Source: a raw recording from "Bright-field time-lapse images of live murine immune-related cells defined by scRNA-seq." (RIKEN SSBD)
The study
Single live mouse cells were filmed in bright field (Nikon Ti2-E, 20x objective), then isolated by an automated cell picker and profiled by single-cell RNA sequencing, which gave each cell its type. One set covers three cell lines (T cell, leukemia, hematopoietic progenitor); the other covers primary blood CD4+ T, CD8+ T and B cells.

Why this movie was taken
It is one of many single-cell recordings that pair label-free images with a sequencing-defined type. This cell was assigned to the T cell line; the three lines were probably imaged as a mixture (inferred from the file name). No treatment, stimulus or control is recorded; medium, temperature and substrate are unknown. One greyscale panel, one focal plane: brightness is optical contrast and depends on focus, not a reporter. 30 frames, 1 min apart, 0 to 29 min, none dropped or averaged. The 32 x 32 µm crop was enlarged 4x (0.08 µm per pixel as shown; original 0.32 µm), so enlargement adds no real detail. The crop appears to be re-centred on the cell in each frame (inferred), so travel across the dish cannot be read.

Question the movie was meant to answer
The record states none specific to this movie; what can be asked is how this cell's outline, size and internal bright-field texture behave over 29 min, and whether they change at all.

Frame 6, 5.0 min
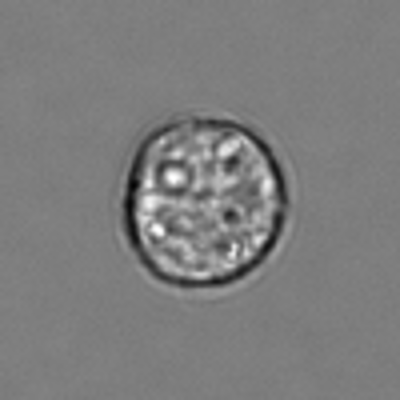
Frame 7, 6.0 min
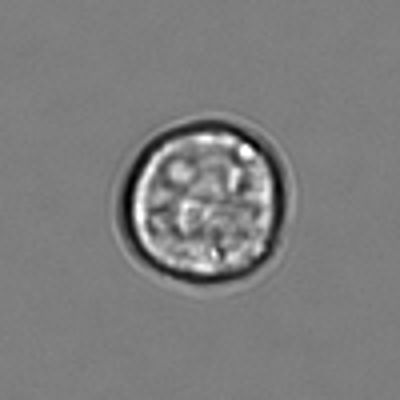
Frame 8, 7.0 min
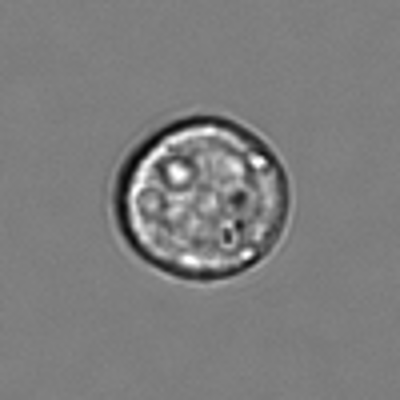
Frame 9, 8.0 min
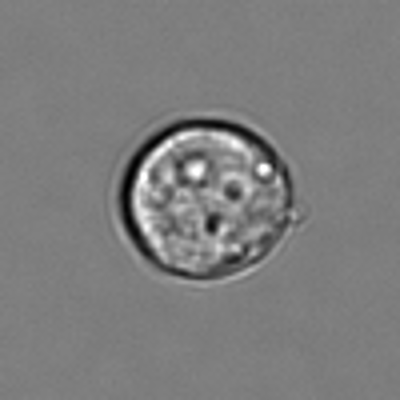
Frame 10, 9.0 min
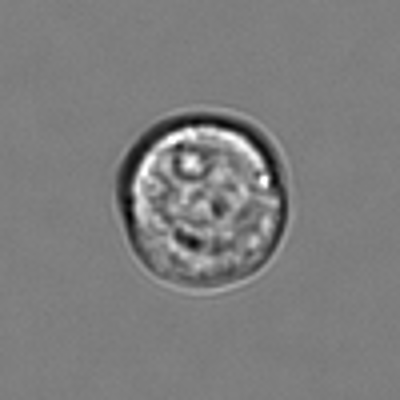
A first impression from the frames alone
The cell contents turn in episodes: a swing one way, a pause, a larger swing back, then about 13 min of arrest at the edge. Seen in frames, if the edge granule is one object: its angle from the cell top goes from about 25° at 5.0 min to about 70° at 9.0-10.0 min and pauses. It then sweeps back to within about 10° of the top by 16.0 min, at up to about 20° per minute. From 16.0 to 29.0 min a granule stays near the top. The notes describe single swings, but the full trace looks like rocking followed by arrest. Inference: a loosely held cell may turn about a vertical axis and then gain an anchor, or cortical flow may turn it and then stop. Medium convection would also turn a free cell, but it would not obviously explain an abrupt, lasting stop. Re-centring of the crop removes translation, not rotation.

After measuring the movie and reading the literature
Bright spots in one T cell swing back
In one round mouse T-line cell a bright edge spot, or several mistaken for one, swung by tens of degrees and back over about 11 minutes and then a spot stayed near the top, but whether the whole contents turned and then stopped could not be established.

The claim needs three things: that the contents turn as a body, that one granule is followed, and that turning then stops. None is fully established in this one cell.

The test of the first, made with the spot and the central vesicle masked, exceeds its mirror-image null in 4 of 25 steps: 0 of 5 outward, 3 of 6 on the return, 0 of 13 after frame 17. With only the spot masked, agreement looked better (-72 against -66 deg on the return), but much of that came from the vesicle. What survives is a coherent turn over 3 min, frames 11 to 14: texture -48, vesicle -43, spot -19 deg. In the next 3 min the spot moves -47 deg, the vesicle about +6, and the texture gives no usable answer.

Spot angles are as the reader described: 21 to 73 deg in frames 6-11, 73 to 7 in frames 11-17, then a spot between -4 and +14 deg. But the spot jumps inward from 5.2 to 3.7 um at frame 12 and two rim spots are visible by frame 15, so tilt or an exchange of spots is likely. After frame 23 the top spot changes form and is weak in frame 26.

Arrest is untested for the contents. A spot is confined, more tightly than shuffled steps would give (P 0.001 to 0.0085, post hoc). The vesicle still ranges from -10 to -59 deg, but near the centre angles are noisy. Direct registration of late frames is at or below mirror level.

Projection matters: one focal plane cannot separate tilt from granules passing through focus, sampling at 1 min allows exchange of identity, and re-centring adds error, largest near the centre. These could produce the single-granule track and the pause. They do not easily produce the 3 min coherent turn. Of 5 other movies, 1 shows a possible slow reversing swing of a blob (leukemia), 1 is steady within 4 deg in 29 of 29 steps, 3 are unreadable, and 0 show swing then arrest.

I favour a loosely held cell that rocks and tilts, with several spots read as one (about 45%). Internal turning (25%), focus exchange alone (15%), cortical flow (10%) and a new anchor (5%) remain. Cause and mechanism are untested; convection cannot be judged without neighbours.

The record does not mention it, and no paper was found. The nearest paper opened describes cortical flow in detached Dictyostelium (PMC12849310); a reversing swing of spots in one T-line cell is all that is added. Low interest. Fast stacks with a surface bead and neighbours in view would settle it.

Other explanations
1. Internal turning or organelle transport within a still cortex, about 25%. FOR: spot, vesicle and texture move by different amounts. AGAINST: coherent turn in frames 11->14; cortex cannot be marked.
2. Different granules entering and leaving focus, as the whole account, about 15%; a contributor is likely. FOR: jump in radius, second rim spot, changing form. AGAINST: smooth runs in frames 7-11 and 14-17, and texture turn in 11->14.
3. Cortical flow carrying edge spots and then ceasing, about 10%. FOR: in frames 14->17 the spot moves along the rim while the vesicle does not; spot stays later. AGAINST: two rim spots do not keep their spacing (46 deg in frame 15, 37 in 16, 44 in 17), and the interior turns in frames 11->14. No cortical marker.
4. New anchor at about 16 min, about 5%. FOR: later confinement of the spot. AGAINST: vesicle still moves; contact not imaged.
5. Medium convection or stage shocks: possible driver of the leading explanation; no neighbour in the crop, simultaneity of movies unrecorded. Not testable.
6. Crop re-centring or segmentation error: degrees at the rim, tens of degrees near the centre; cannot make the 66 deg rim swing.

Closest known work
Nearest opened: PMC12849310 (passages): detached Dictyostelium cells show retrograde cortical actin and myosin flow and surface waves, while surface particles do not move. Same: weakly held cells with cortical movement. Differs: fluorescence, agar overlay, steady flow, no reversing turn of contents. Left as new: only a reversing swing of bright spots in one mouse T-line cell, mechanism unknown.
PMC2705188 (opened, passages): contractility of non-adhering cells after microtubule depolymerisation; no rotation passage returned; cites Paluch 2005 on shape oscillations (not opened).
PMC3236752 (opened, passages): suspended cancer cells turned as a whole by a magnetic field; externally driven.
PMC11355451 (opened): frame alignment; lateral stage motion only.
PMC5323858 (not opened, abstract): dielectrophoretic cell rotation. PMC4802043 (not opened, abstract): centrosome tethered to the nucleus in resting lymphocytes. Nuclear rotation is established knowledge from memory, not searched: quota ended.

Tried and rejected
Unmasked polar correlation: partly reliable. Cartesian registration: 5 of 29 steps above mirror null, rim shading inflates the null. Polar registration within 4.8 um, unmasked: 16 of 29. Spot masked: 18 of 25 above 0.37, null from 13 pairs only. Spot and vesicle masked: 4 of 25 above 0.42; this is the test I rely on, and it removed my earlier claims of a -72 deg bulk turn and of continuing texture motion after 16 min. It also uses fewer pixels, so has less power; not exceeding the null is not evidence of rest. It was not calibrated on a known turn. Cumulative single steps rejected because errors add. Shared timing not tested. Shuffle test descriptive only.

